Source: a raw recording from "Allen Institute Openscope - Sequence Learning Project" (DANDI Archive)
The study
Head-fixed mice on a running wheel passively watched three 2 s natural movie clips (A, B, C) while four visual cortical areas were imaged at two depths each. The project asks whether cortical neurons come to predict a learned sequence, and whether this is common to several areas.

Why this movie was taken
It is one of many recordings, an excerpt not chosen for what it shows, from a random-order session after three A-B-C training sessions, 25 min in. Awake male mouse 690567 (148 days, Cux2-CreERT2;Camk2a-tTA;Ai93) expresses GCaMP6f in upper-layer excitatory neurons (brighter when a cell fires). Two-photon, primary visual cortex, 169 µm deep. Left: fluorescence. Right: dF/F against each pixel's median in this clip, 0 to +29%; flickering speckle is noise. 142 frames, about 0.42 s apart, 0 to 59.32 s; 1.21 µm per pixel. Four raw frames averaged per frame, motion-corrected by the authors, smoothed; no bleaching correction. Onsets every 2 s: C -1.2, 0.8; A 2.8; grey 4.8; B 6.8-16.8; A 18.8; B 20.8-24.8; A 26.8; B 28.9; C 30.9; A 32.9; C 34.9; A 36.9; grey 38.9; B 40.9; C 42.9; grey 44.9; C 46.9; grey 48.9, 50.9; B 52.9; grey 54.9; B 56.9; C 58.9. Running (3 s means): 1-2 cm/s to 6 s, 21-56 during 6-45 s, 20, 3, 8 during 45-54 s, then 37-47.

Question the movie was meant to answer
Does fluorescence in this field change over the minute, where, and is any change related to the clips, grey screen or running?

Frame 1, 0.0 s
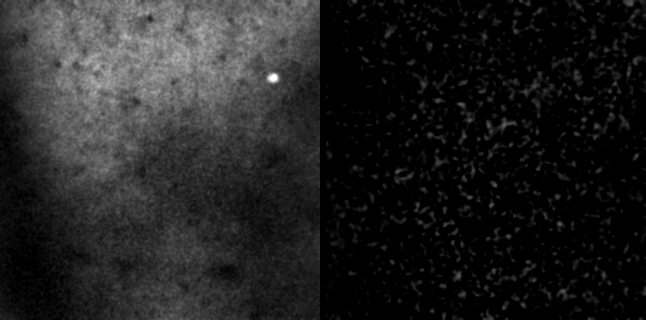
The tissue is layer 2/3 of primary visual cortex in an awake mouse, where Cux2-lineage excitatory neurons make GCaMP6f. When one fires, calcium enters through voltage-gated channels and the indicator brightens within a few hundred milliseconds, then fades over about a second, so each frame reports recent spiking rather than single spikes. These neurons combine thalamic and layer 4 visual input with local recurrent, inhibitory and feedback signals, and in other work locomotion and arousal often raise their gain. The random order of clips and grey tests whether activity follows the image, the animal's state, or an expectation left by A-B-C training.

At this moment the mouse is nearly still and clip C is more than halfway through. Most of the fluorescence is a diffuse haze, probably neuropil (dendrites and axons) with out-of-focus cells, and few somata stand out. Small dark spots are probably vessels or unlabelled cell bodies, and the broad dim regions probably lie under surface vessels. One compact body is very bright yet shows no dF/F excess, so it is at or below its own median: perhaps an indicator-overloaded cell, not one caught firing. Elsewhere dF/F is weak speckle with no clear active soma, so no population response to C is detectable here.

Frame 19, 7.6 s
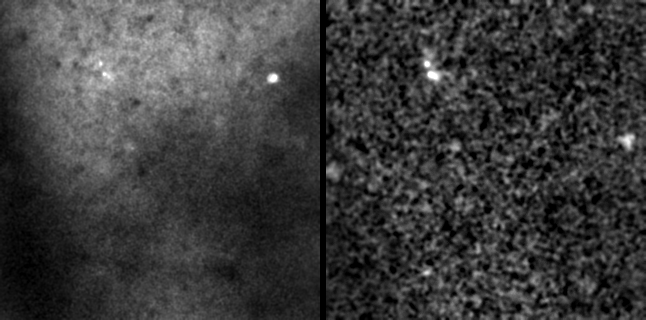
The network moves from sparse, scattered firing to a weak, field-wide rise plus a few strongly active cells, as running begins at about 6 s and clip B at 6.8 s. Before that, single neurons take brief turns. One lights at the end of C (2.5-2.9 s) and one near the lateral edge lights 0.6-1.0 s into A (3.4-3.8 s). The brightest rises just after grey onset (5.0 s), peaks near 5.5 s and is gone by 6.3 s, as expected of a short burst. That burst comes with no clip on the screen and begins while the mouse is almost still. At 7.2 s, 0.4 s into B, another cell lights, and by 7.6 s a neighbouring pair is bright, visible even in raw fluorescence, with another spot near the lateral edge. The brightest of these sites measure about 10 µm across, so they are probably somata or thick dendrites of firing cells.

The diffuse rise, nearly 6% at 7.6 s, probably reflects neuropil, driven by the clip or by arousal-linked cholinergic and noradrenergic input. B onset coincides too closely with running to separate the two. The tissue shows no measurable sideways shift and no clear loss of sharpness, so movement is unlikely to be the main cause. The very bright body still shows no excess, consistent with a saturated, unresponsive or merely quiet cell.

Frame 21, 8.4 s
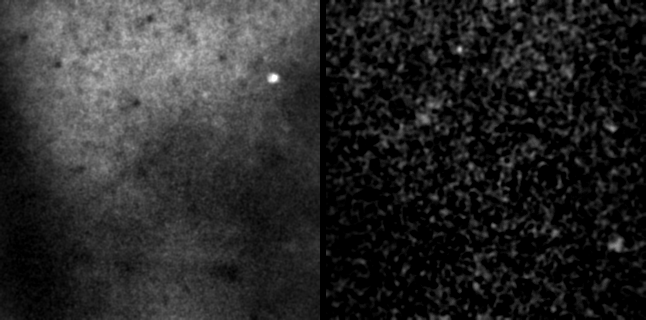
The field-wide rise does not last: it holds through 8.0 s, but by 8.4 s, 1.6 s into B, it has fallen to about 1.5% above its median, though the mouse is still running and clip B is still on screen. A steady locomotion gain should have held up. A natural movie's features change within it, so visually driven neuropil input may fall with them, or the rise was a brief onset volley. Screen light leaking into the detector could also contribute. The tissue keeps its fine structure and position through the fall, so nothing points to a depth shift.

The bright pair is almost gone one frame later, leaving only a faint trace at 8.0 s. That is possible after a few spikes: GCaMP6f in transgenic mouse V1 can fade with a half-time of about 140 ms (PMC4177405). The pair can therefore still be somata or thick dendrites of neurons that fired briefly.

The spot near the lateral edge dims to a faint remnant at 8.0 s, and another, below it, appears at 8.0 s and persists at 8.4 s, as expected of a neuron spiking for longer. Cells taking turns like this could be answering successive features of B, but one showing cannot separate that from spontaneous firing.

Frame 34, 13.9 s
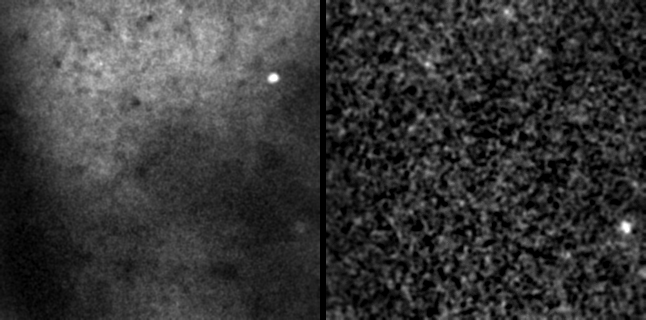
A few neurons now fire at preferred moments within the repeating clip B, rather than staying active throughout. One compact cell, faintly visible in raw fluorescence too, lights at 10.9-11.4 and 13.0-13.5 s, just after two B onsets, at the same place that lit at 7.2 s, and is dark at 12.2 and 13.9 s. It skips the showing that began at 8.8 s, so the response is frequent but not certain. A weaker site lights at the same two B-to-B transitions. Near the lateral edge, the site lit at 8.0-8.4 s returns at 12.2 s, both late in B, while a close neighbour fires 0.7-1.1 s into two showings (11.8 and 13.5-13.9 s).

The diffuse signal is lowest around each B onset (8.8, 10.9, 13.0 s) and rises by several per cent about 0.6 s into the two most recent showings (11.4, 13.5 s), so neuropil input may follow the movie too.

Running continues throughout, so it alone does not explain these repeats. Different cells lit at different phases also make whole-tissue movement an unlikely cause. Nothing here separates sensory drive from expectation, because each B is also followed by another B.

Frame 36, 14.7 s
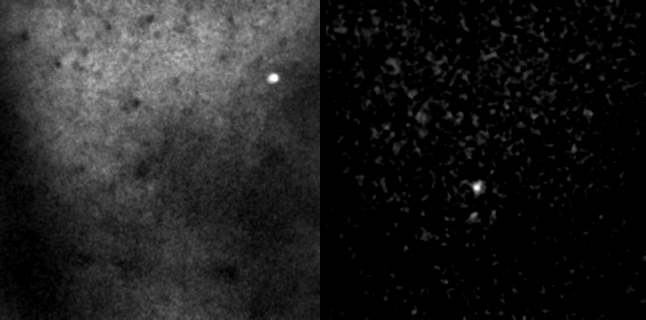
Field-wide fluorescence drops within a single frame late in B, as it did in the earlier showings, so the fall belongs to the clip's rhythm. The haze stays 4-5% above its median through 14.3 s, then sits about 2% below it at 14.7 s, just before the next B onset at 14.8 s. The dimmer half loses proportionally most, but bright tissue loses more in absolute terms, as falling calcium in labelled neuropil would give. Screen light leaking in may add to it but would subtract equally everywhere. The dark vessels or unlabelled somata keep the same contrast and position, so the tissue has probably not moved in depth, although running continues.

The lateral-edge cell bright at 13.9 s is only a faint patch by 14.3 s, as indicator calcium clears. Another compact spot flashes at 14.3 s, 1.5 s into B, and is lost by 14.7 s. The spot that then appears, faintly visible in raw fluorescence, lies where the weaker transition site lit around 10.9 and 13.0 s. It is probably a small neuron or process answering the end of B. The 14.3 s spot sits where a faint one showed at 12.2 s, so it too may be tied to late B, though that earlier signal was weak.

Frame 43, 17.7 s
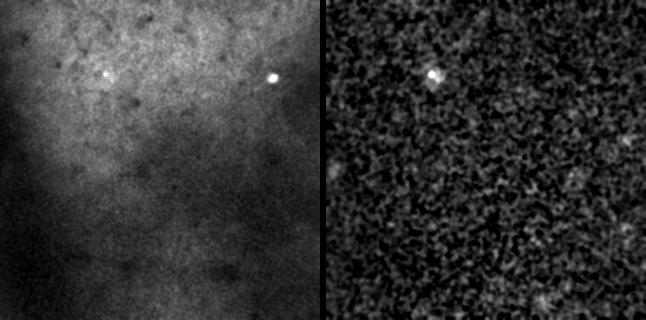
Individual neurons fire in the same order through two showings of clip B, strong evidence for stimulus-locked activity. A compact site lights at the B-to-B transition (14.7 and 16.8 s), another about 0.4 s into B (15.1 and 17.2 s), and a third at about 0.8 s (15.6 and 17.7 s), where one of two bright points returns. A fourth lights late, about 1.6 s into B (16.4 s), where the 14.3 s spot was. The second is the cell that fired just after B onsets at 7.2, 10.9 and 13.0 s, and the third lies in the pair that lit 0.8 s into B at 7.6 s, so the order extends beyond two showings. Each is probably driven by a particular image feature; in other work nearly all V1 neurons prefer particular segments of a movie (PMC10619982). The first lights too early to answer the new clip, so it probably follows the end of the last, though anticipation is not excluded.

The field-wide signal repeats too, collapsing at 14.7 and 16.8 s and recovering within a second. Neuropil may follow the clip, and leaked screen light may add to it. Tissue displacement would have to recur at the same clip phase each time, and no loss of focus accompanies it.

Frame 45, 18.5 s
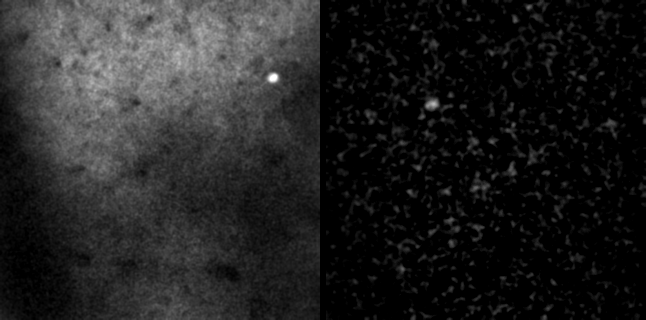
Activity passes from one site to a neighbour as clip B nears its end. The cell firing at 17.7 s is no longer distinct at 18.1 s, when a weaker spot appears close by. That spot stays in place and looks more compact at 18.5 s, and it lies where spots lit 1.5-1.6 s into the two previous B showings (14.3 and 16.4 s). It is therefore probably one neuron or process answering the same late feature of B for a third time running. Faint patches near the lateral edge also fade, at the limit of detection.

The field-wide signal drops again, mostly between 18.1 and 18.5 s, as it has around the end of each B so far. The drop comes about 0.3 s before clip A starts, so A cannot cause it; it belongs to late B. Bright, densely labelled tissue loses nearly twice as much raw signal as dim tissue. Falling neuropil activity should do that, whereas a darker end to the clip leaking less light should subtract equally everywhere, so leakage can be only part of it. The dark vessels or unlabelled somata change no more than they usually do between frames. The mouse keeps running, so its state alone does not explain the drop.

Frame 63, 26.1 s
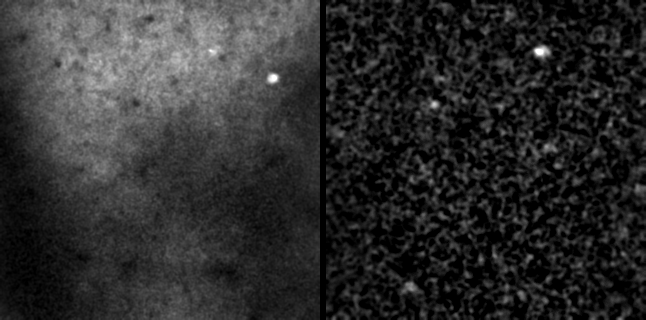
Neurons keep firing at fixed moments of their clips, through the switch to A and back to B. The late-B site of 18.1-18.5 s lights again at 24.4 s, 1.6 s into B, and at 26.1 s, 1.3 s into B. It is not distinct at 22.3 s, 1.5 s into another B, so its drive fails at times, perhaps because eye position or inhibition varies from showing to showing.

In clip A, one site lights at the switch (18.9-19.4 s) and a lateral-edge cell at 19.4-19.8 s, 0.6-1.0 s in, where a cell fired at the same phase of the previous A (3.4-3.8 s). Two widely separated cells are bright at 21.0 s, and they differ in cause: one was already lit at 20.6 s, late in A, while the other is the cell that follows B onsets. That B-onset cell fires again at 23.1 and 25.2 s, now after A as well as after B. The B-transition site returns at 24.8 s and the 0.8 s pair at 25.7 s. The brightest site at 26.1 s is close to the B-onset cell but is a different structure.

The field-wide signal is low at B-to-B transitions and recovers within the clip; it is also low mid-A, so dips are not exclusive to B. Leaking screen light could add to these swings, but not to the isolated flashes.

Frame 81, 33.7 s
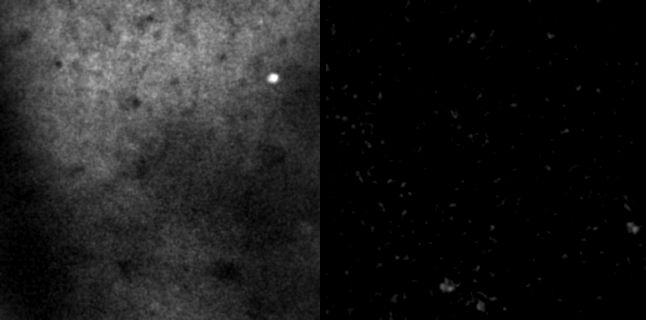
A neuron near the lateral edge answers clip A reliably: it lights 0.5-1.0 s into A at 27.3-27.8 s and again, faintly, 0.8 s into A at 33.7 s, at the same place as at 3.4-3.8 and 19.4-19.8 s. All four A showings so far have drawn a response, two after B and two after C. It still exceeds its median at 33.7 s while nearly the whole field falls below its own, so a brighter background cannot explain it.

Other cells keep to their own phases. The late-A cell of 20.6 s flares again at 28.6 s, the B-onset cell at 29.0 s and the pair at 29.4-29.9 s, and a crescent-shaped soma near the lateral edge lights 1.4 s into B (30.3 s). A compact cell then flares strongly as C ends (32.8 s, more than 50% above baseline at its centre), where one lit at the end of C at 2.5-2.9 s. The brightest site of 26.1 s does not return.

The field-wide signal is high mid-B (26.1, 29.9 s) and low early in A (27.3, 33.7 s), with continued running. That strengthens its link to clip content, through neuropil drive, leaked screen light or both. C starts moderate and is low by 32.4 s, but one full showing here cannot establish a pattern.

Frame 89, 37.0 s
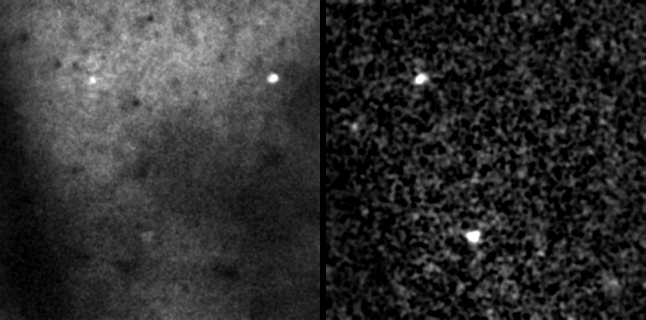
Individual neurons fire one after another through the end of A, all of C and the switch back to A, with clear somatic signals. At 34.1 s, 1.2 s into A, a cell at the field margin lights as a ring, as expected when GCaMP6f fills cytoplasm but not the nucleus; it also lit at this phase of A at 28.2 s. It has dimmed by 34.9 s and is gone by 35.3 s, matching indicator decay after a burst. The late-A cell of 20.6 and 28.6 s is bright at the A-to-C switch and leaves a faint remnant 0.4 s later. It has now done the same before B and before C, so it follows A rather than what comes next. The late-C cell of 32.8 s lights again at 36.6 s and persists at 37.0 s. A neighbour of the late-A cell also flares at 37.0 s, just as A starts, as it did at 18.9 s. Each frame averages 0.42 s, so an early response to A is possible.

The field-wide signal is low late in C, as at 32.4 s, then jumps everywhere in the frame that spans A's onset. Bright and dim tissue gain almost the same raw signal, which fits leaked screen light better than neuropil calcium for this jump. Running stays high, so it does not explain this turnover.

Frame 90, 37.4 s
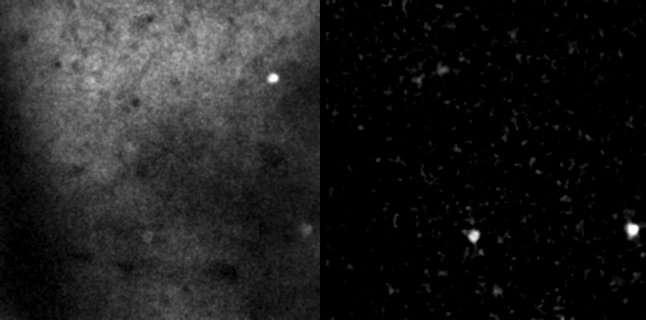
The lateral-edge neuron that answers clip A fires again: a compact soma there, also visible in raw fluorescence, lights between 37.0 and 37.4 s, about 0.5 s into A. It sits at the same place as in the four earlier A showings, so it has now responded to all five. Two of those followed B and three followed C, so it tracks A itself and does not need the trained C-to-A order.

The cell that flared at the C-to-A switch still glows, somewhat dimmer, as expected of calcium decaying after a burst, perhaps with further spikes. It also stayed lit over two frames at the start of A at 18.9-19.4 s. The neuron that began late in C has nearly gone in the same 0.4 s, as it did early in the previous A; its firing has probably stopped with the clip that drives it.

The field-wide signal collapses again, as early in A at 27.3 and 33.7 s. This fall, unlike the jump before it, is about 1.7 times larger in bright than in dim tissue, so falling neuropil calcium probably contributes alongside any change in leaked screen light. The two bright somata stand out despite the drop.

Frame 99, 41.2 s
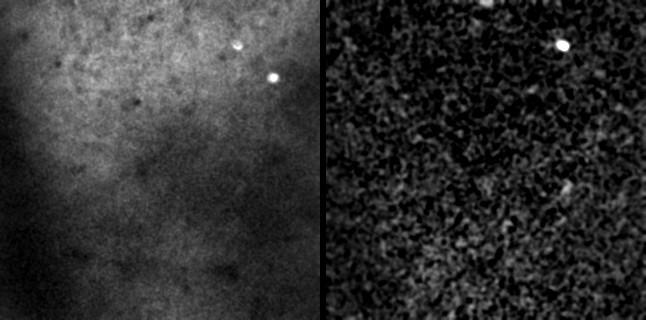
A handful of neurons again hand activity on one to another, and one stays active through the grey screen, when no clip feature can be driving it. The lateral-edge cell fades through 37.9 s, as calcium decays. By 38.7 s, late in A, the late-A cell lights with a thin extension, probably a dendrite, and dims by 39.1 s.

The grey-period cell begins by 39.1 s, 0.2 s after A ends, peaks at 39.5 s and stays lit to 40.8 s, with a second rise at 40.4 s, probably from repeated spiking. It is the same cell that fired strongly in the first grey screen (5.0-5.9 s) and it has been silent during the clips between. It therefore probably responds to the loss of the clip or to the grey screen itself. The first response began with the mouse almost still and this one comes during fast running, so running is not required. Both greys followed A, so a signal that the trained B is missing is not yet excluded. By 41.2 s, 0.3 s into B, it has gone and the B-onset cell shines strongly as a crescent, consistent with a dark nucleus.

The field-wide signal sinks gradually between 39.5 and 40.4 s. If the grey is uniform, leaked light should hold steady, so decaying neuropil activity probably contributes.

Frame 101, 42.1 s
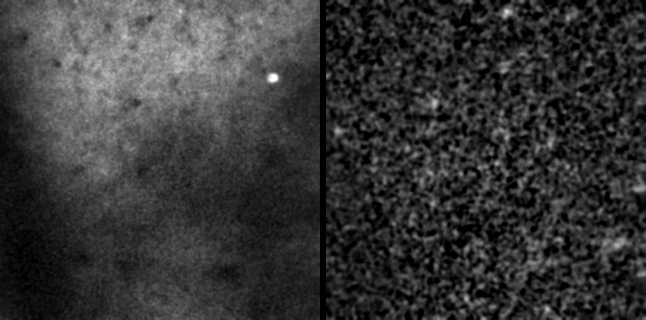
The strongest signal of this stretch ends abruptly, as expected of a brief burst in a neuron tied to clip onset. The crescent-shaped soma that saturated dF/F 0.3 s into B keeps only a weak remnant 0.4 s later. It is the B-onset cell seen in most earlier showings, with the same position, a soma-like width of about 11 µm and a nucleus that stays dark, so it is a firing neuron rather than a structure carried through focus. The fall fits GCaMP6f, which in transgenic mouse V1 can fade with a half-time near 140 ms (PMC4177405).

The sequence then continues. A small site in the pair that prefers 0.8 s into B, also visible in raw fluorescence, flashes at 41.7 s and is faint by 42.1 s. By then a site near the field margin, a late-B neighbour and a lateral-edge patch are faintly lit. The grey-period cell stays dark. These cells answer B after a grey screen much as they did after B or A, so their drive is probably the clip itself.

The field-wide signal recovers by 41.7 s and largely holds at 42.1 s, resembling earlier early-B recoveries, with neuropil drive and leaked screen light both possible.

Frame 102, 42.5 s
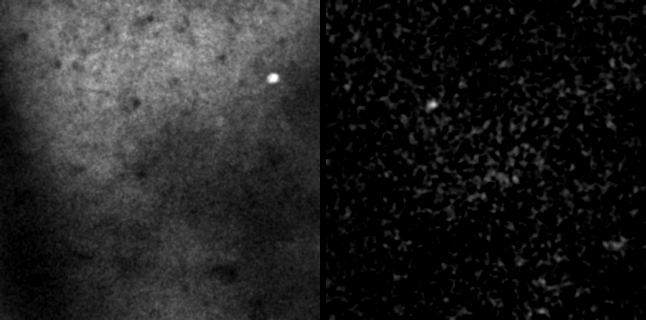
One neuron, or a thick process, becomes more active late in clip B while the tissue around it dims. A site that was faint at 42.1 s is compact and clearly brighter at 42.5 s, 1.6 s into B. It rises as nearly the whole field falls, so background light cannot explain it, and further spiking probably adds calcium. It occupies the same place as the site active 1.3-1.7 s into B at 14.3, 16.4, 18.1-18.5, 24.4 and 26.1 s, so it is probably the same cell answering the same feature. An irregular patch near the lateral margin, where a cell has lit late in several B showings, also survives the drop, as expected of a soma or a few processes still clearing calcium.

The field-wide signal collapses about 0.4 s before C begins, as it did late in B between 18.1 and 18.5 s, so the drop belongs to B and is not a response to C. The repeat strengthens a link to clip content, with running still fast. Bright tissue loses about 1.7 times as much as dim tissue, which fits falling neuropil activity, with less leaked screen light possibly adding to it. The very bright body stays put, so a large sideways shift is unlikely.

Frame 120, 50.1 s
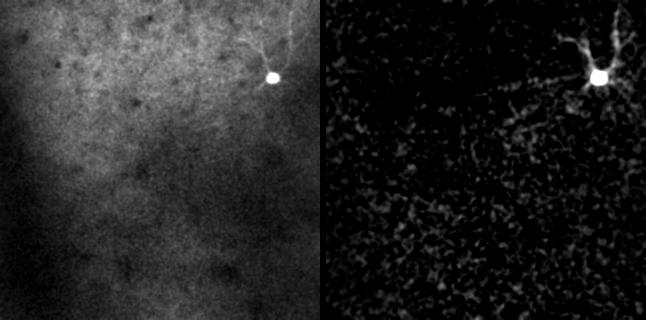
The very bright neuron finally fires strongly, probably in a burst: at 50.1 s its soma saturates dF/F and its dendrites stand out even in raw fluorescence. Backpropagating spikes can carry calcium entry into dendrites, though local dendritic events could add to it. Because the soma holds its place and the surrounding dark spots barely change, movement is an unlikely cause. The cell was neither permanently saturated nor unresponsive; it is probably indicator-rich and was mostly quiet. It fires 1.2 s into grey, as the mouse has nearly stopped running. Offset of C, a change of state and spontaneous bursting all remain possible.

Before that, the network gives its largest joint response so far. A cell at the field margin becomes intense 0.6 s into C (47.5 s), and at 48.0 s at least five other somata or processes flash together, some more than 50% above baseline and one a clear ring. Most are gone or fading by 48.4 s, while the margin cell still fades at 48.8 s. This did not happen in earlier Cs, and it comes as running slows, so the stop may matter more than the image.

Elsewhere the late-C cell fires at 44.6-45.0 s, and the grey cell glows at 46.3-46.7 s in a grey that followed C. It therefore does not need A's offset or a missing B. The field-wide signal rises at 47.5-48.0 s and is low late in C again.

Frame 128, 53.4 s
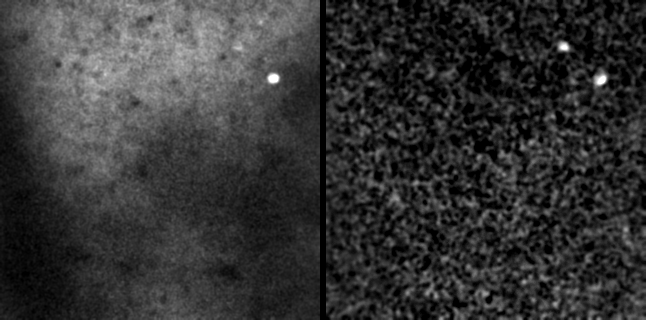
The bright neuron's burst spreads further and then winds down. At 50.5 s, 1.6 s into grey, more dendrites light up around the soma, so spiking probably continued and invaded much of the arbor. By 50.9-51.3 s the dendrites are lost while the soma stays saturated. The glow around it falls to about a third of its peak by 51.7 s, then holds almost level until 53.0 s before dimming at 53.4 s. Thin dendrites have more membrane per volume and pump calcium out sooner. A level plateau is not simple clearance, so some further spiking probably sustains the soma, though abundant indicator may also slow its decay. Growth this late into grey, with the mouse barely moving, makes a brief response to C's offset less likely than spontaneous bursting.

Other cells also fire during grey. A small site flashes at 51.7 s, and the cell that prefers grey lights at 52.2-52.6 s, this time in a grey that followed grey, so it does not simply mark the end of a clip. The cell already lit at 53.0 s is the B-onset cell, and it persists at 53.4 s; each frame averages 0.42 s, so this fits its usual early response.

The field-wide signal starts low and stays near its median through grey, then jumps 0.5 s into B. Fast running is therefore unnecessary for this rise, but neuropil drive and screen light remain inseparable.

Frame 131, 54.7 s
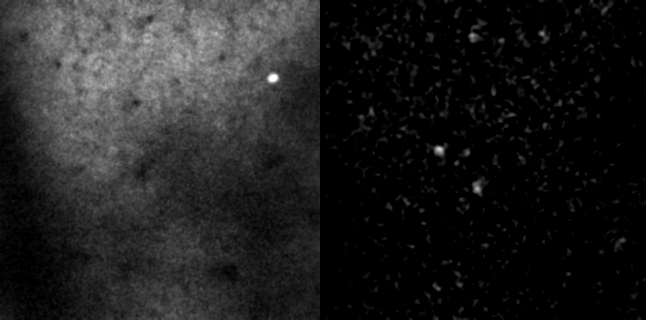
The bright neuron's long calcium signal finally ends. Its soma falls from about 18% above baseline at 53.4 s to 12% at 53.9-54.3 s and is indistinct by 54.7 s. A plateau lasting to 53.0 s followed by complete loss within about two seconds looks more like spiking that continued and then stopped than like slow release of calcium from an overloaded indicator. The B-onset cell also goes dark by 53.9 s, as after a short burst.

Other cells take over late in B, at phases they have used before. At 54.3 s, 1.4 s into the clip, the lateral-edge soma that shone as a crescent at 30.3 s does so again, consistent with a dark nucleus, while two small sites flash far from it, one of them the late-B site of 42.5 s. By 54.7 s only a faint remnant of the lateral cell remains, and two sites light mid-field. One is new, the other the site that marks the end of B. Running resumes around now, but cells returning at their usual clip phases point to the clip.

The field-wide signal collapses between 54.3 and 54.7 s, before grey begins. This repeats the late-B drop and is nearly twice as large in bright tissue, which supports falling neuropil activity, though leaked screen light may contribute.

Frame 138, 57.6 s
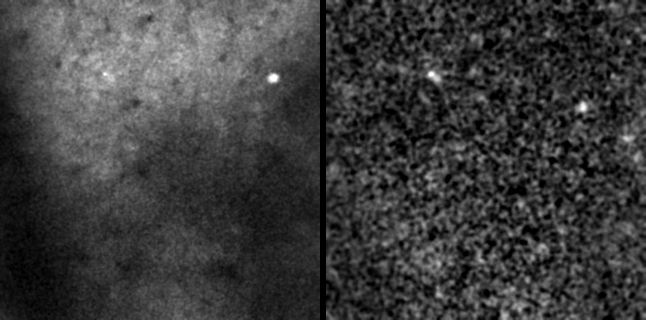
The network goes quiet as grey begins, except for the cell that prefers grey, and the background then recovers in two steps, the first without any clip. The two mid-field sites of 54.7 s are gone by 55.1 s. The grey cell appears faintly at 55.5 s, is clear at 56.0 s, 1.1 s into grey, and fades at 56.4 s. It has now fired, at least weakly, in every grey screen, whatever came before it, and whether the mouse ran or not.

The field-wide signal is lowest at 55.5 s and back at its median by 56.8 s. B starts only at 56.9 s, and leaked light from a steady grey screen should not change. Bright tissue also regains far more raw signal than dim tissue. Recovering neuropil activity is therefore likely, perhaps helped by resumed running, although fast running did not prevent the earlier grey decline.

At 57.6 s, 0.7 s into B, the signal jumps everywhere, repeating the early-B recovery. Two compact sites exceed that background. One, with a short extension and clear in raw fluorescence, lies in the pair that has lit at this phase since 7.6 s, so it is probably the same neuron or dendrite driven by B. The other and a weaker lateral-edge site are less certain. The B-onset cell fails this time.

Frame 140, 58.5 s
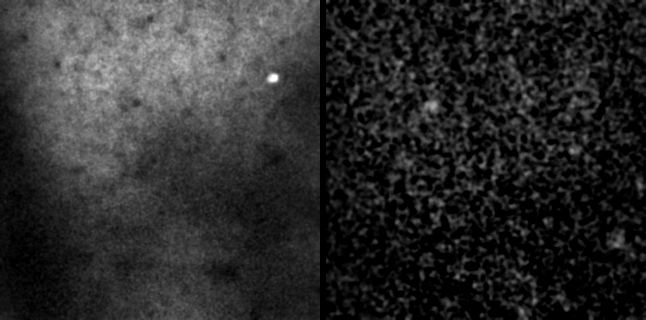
The active cells change over late in clip B, following the order of earlier showings. The two compact sites lit at 57.6 s are almost gone by 58.1 s, so each probably carried only a few spikes or is a thin process that clears calcium fast. A small site at the field margin flashes at 58.1 s only, where one lit 1.2-1.3 s into B at 10.1 and 42.1 s. Two weaker, soma-sized patches last longer: one near the lateral edge is present at 58.1 and 58.5 s, while another, faint at 58.1 s, holds or strengthens at 58.5 s as the tissue around it dims, so background light cannot explain it. These are the places of the lateral late-B cell and of the site active about 1.5 s into most B showings, so both are probably the same neurons answering late B again.

The field-wide signal largely holds at 58.1 s, then falls by about half at 58.5 s, roughly 0.4 s before C, but stays above its median. Similar late-B drops have preceded A, grey and C, so they follow B's content better than expectation of the trained C. This fall is nearly equal in bright and dim tissue, so less leaked screen light is a real possibility here. The very bright neuron shows no new burst despite fast running.

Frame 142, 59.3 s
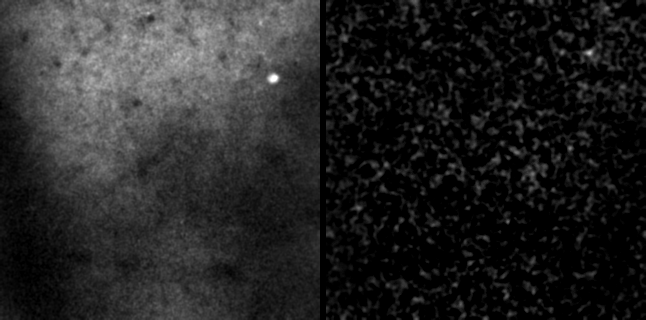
A scattered set of neurons or processes becomes active together at the B-to-C switch, then falls silent within a frame. The two soma-sized patches of 58.5 s are lost by 58.9 s, when several other compact sites flare, the strongest in mid-field and near the lateral edge. The mid-field one is the site that has marked the end of B since about 10.9 s, and C has barely started, so it probably answers the end of B. It has lit when B, grey or C came next, which argues against anticipation of C. The others were not seen at earlier transitions.

By 59.3 s, 0.4 s into C, all have gone and one small site appears near the field margin. It lit at the same early phase of C at 31.1, 35.3 and 43.3 s, so it is probably driven by C. It lies along the path of a dendrite of the very bright neuron, so it may be a local dendritic signal or a separate process. The dark vessels or unlabelled somata do not sharpen, so movement is not needed to explain the silence.

Over the minute, then, single-cell activity is sparse and brief, but much of it returns at fixed moments of A, B, C or grey. Field-wide swings follow the clips too, and running alone explains neither.

